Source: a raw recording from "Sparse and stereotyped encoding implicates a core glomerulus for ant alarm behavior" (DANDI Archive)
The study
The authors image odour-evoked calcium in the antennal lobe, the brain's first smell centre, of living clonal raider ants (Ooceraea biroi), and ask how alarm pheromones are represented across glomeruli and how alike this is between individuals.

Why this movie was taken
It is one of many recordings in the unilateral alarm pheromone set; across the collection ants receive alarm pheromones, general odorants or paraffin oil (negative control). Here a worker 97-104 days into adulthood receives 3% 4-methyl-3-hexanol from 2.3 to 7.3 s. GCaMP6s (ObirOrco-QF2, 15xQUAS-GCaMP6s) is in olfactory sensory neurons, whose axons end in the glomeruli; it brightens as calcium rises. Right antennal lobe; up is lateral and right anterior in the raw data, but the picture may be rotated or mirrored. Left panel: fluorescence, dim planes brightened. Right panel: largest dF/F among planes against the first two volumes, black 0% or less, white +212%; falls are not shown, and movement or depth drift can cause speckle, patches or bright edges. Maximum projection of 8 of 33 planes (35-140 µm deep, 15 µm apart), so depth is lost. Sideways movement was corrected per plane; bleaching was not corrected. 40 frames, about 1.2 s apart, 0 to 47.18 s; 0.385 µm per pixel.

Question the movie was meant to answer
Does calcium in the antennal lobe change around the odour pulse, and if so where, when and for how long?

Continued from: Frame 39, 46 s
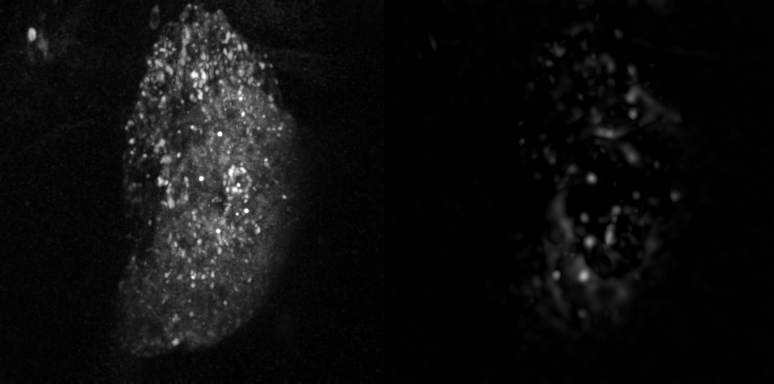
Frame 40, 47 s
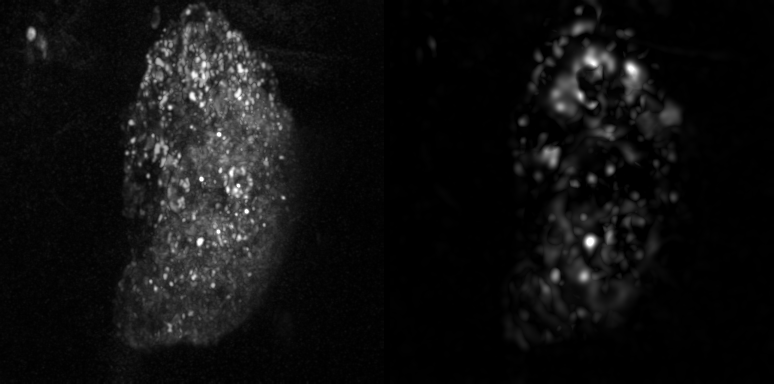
The lobe ends the recording with no convincing odour-evoked input about 40 s after the pulse; the brain has moved again after one volume nearer its starting position. The narrow-end crescent, flank patches and speckle return together as the resting puncta rearrange, repeating a pattern of displacement rather than selective recruitment of glomeruli. Because recent returns lasted only about one volume, my "brief contractions from rest" may be misleading: the displaced posture is now the commoner state, and muscle activity could underlie either direction.

The recurring mid-lobe spot jumps to the top of the scale and brightens in the resting image too. It has risen with nearly every displacement since 8 s and dimmed on each return, so it again follows position, as a punctum moving into focus would. The mid-lobe glomerulus is neither filled nor ringed, consistent with cleared calcium, though this position could hide a remnant. The curved band toward the narrow end persists, as a lasting offset would. The best-supported responses remain the mid-lobe glomerulus and, less strongly, the second unit toward the narrow end.

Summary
Olfactory sensory neurons in the ant's antenna send axons to glomeruli in the antennal lobe, where odour-evoked spikes should let calcium into their terminals and brighten GCaMP6s. At rest (0 s) the terminals already glowed unevenly. During the 2.3-7.3 s pulse, one rounded mid-lobe glomerulus began to brighten by 6 s and was filled by 7 s, about 80% above baseline. It kept rising after the pulse, to about 130% at 11 and 13 s with the brain near its starting position. It then waned steadily from about 15 s, to about 50% at 24 s and 26%, mainly a rim, at 31 s, and was almost gone by 38-41 s. A second unit toward the narrow end rose at 7 s, reached about 120% at 11 s, was still raised at 24 s and was back at baseline by 38 s. Weaker patches at the wide end and on one flank may be further input. The brain repeatedly moved between a near-baseline and a displaced position, clearly at 6 s and from 8 s to the end. Each displacement produced speckle, a narrow-end crescent and a bright mid-lobe spot, which mostly collapsed on return and so probably were not input.

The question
Largely answered. Calcium rises in one mid-lobe glomerulus, probably from about 6 s and clearly by 7 s. It peaks after the pulse, falls by more than half by 24 s and is nearly cleared by 38-41 s, more than 30 s after the odour stops. The 7, 11, 13, 24 and 31 s volumes show this best, because the brain was near its baseline position. A second unit follows a similar course. Another trial of the same odour in this ant lights the same main glomerulus, second unit, wide-end patch and flank patch at similar times, which makes chance movement an unlikely cause, although the last two stay weak here. The compact spot on the main glomerulus's edge did not appear separately in that trial and remains unexplained. Exact onset and duration are uncertain because of movement, bleaching and hidden falls. Without a paraffin oil comparison, odour specificity is not proven, and weak or unsampled glomeruli could be missed.

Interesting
1. The main glomerulus stays loaded long after the pulse, as it does in the repeat trial and with 4-methyl-3-heptanone in this ant. Its sensory neurons may keep firing, odour may linger, or terminals may clear calcium slowly. I am confident of the persistence, not its cause. Measuring odour with a photoionisation detector, recording antennal spikes and varying pulse length would separate these.

2. The main glomerulus also responds to 4-methyl-3-heptanone in this ant, whereas the second unit's site does not. In this species, one alarm-sensitive glomerulus responds broadly and another does not respond to that ketone (PMC11265976). The two units here could be that pair, but this is a guess from response profile alone, and brain position differs between trials. Matching them to an anatomical map and testing more alcohols and ketones would decide.

3. The main glomerulus changes from filled at 11 s to ring-like at 24 and 31 s. Outer-shell terminals could stay active or clear calcium later than the core. Confidence is low, since imperfect realignment could outline a rim. Faster imaging with finer depth steps, a calcium-independent second fluorophore and repeated trials would test it.

4. The brain makes irregular, held displacements, and the displaced position becomes commoner late. Muscle activity is plausible, perhaps related to arousal by the pheromone. I am confident of the movement, but a link to odour is speculative. Filming the muscles and comparing longer pre-odour periods and paraffin oil trials would test it.

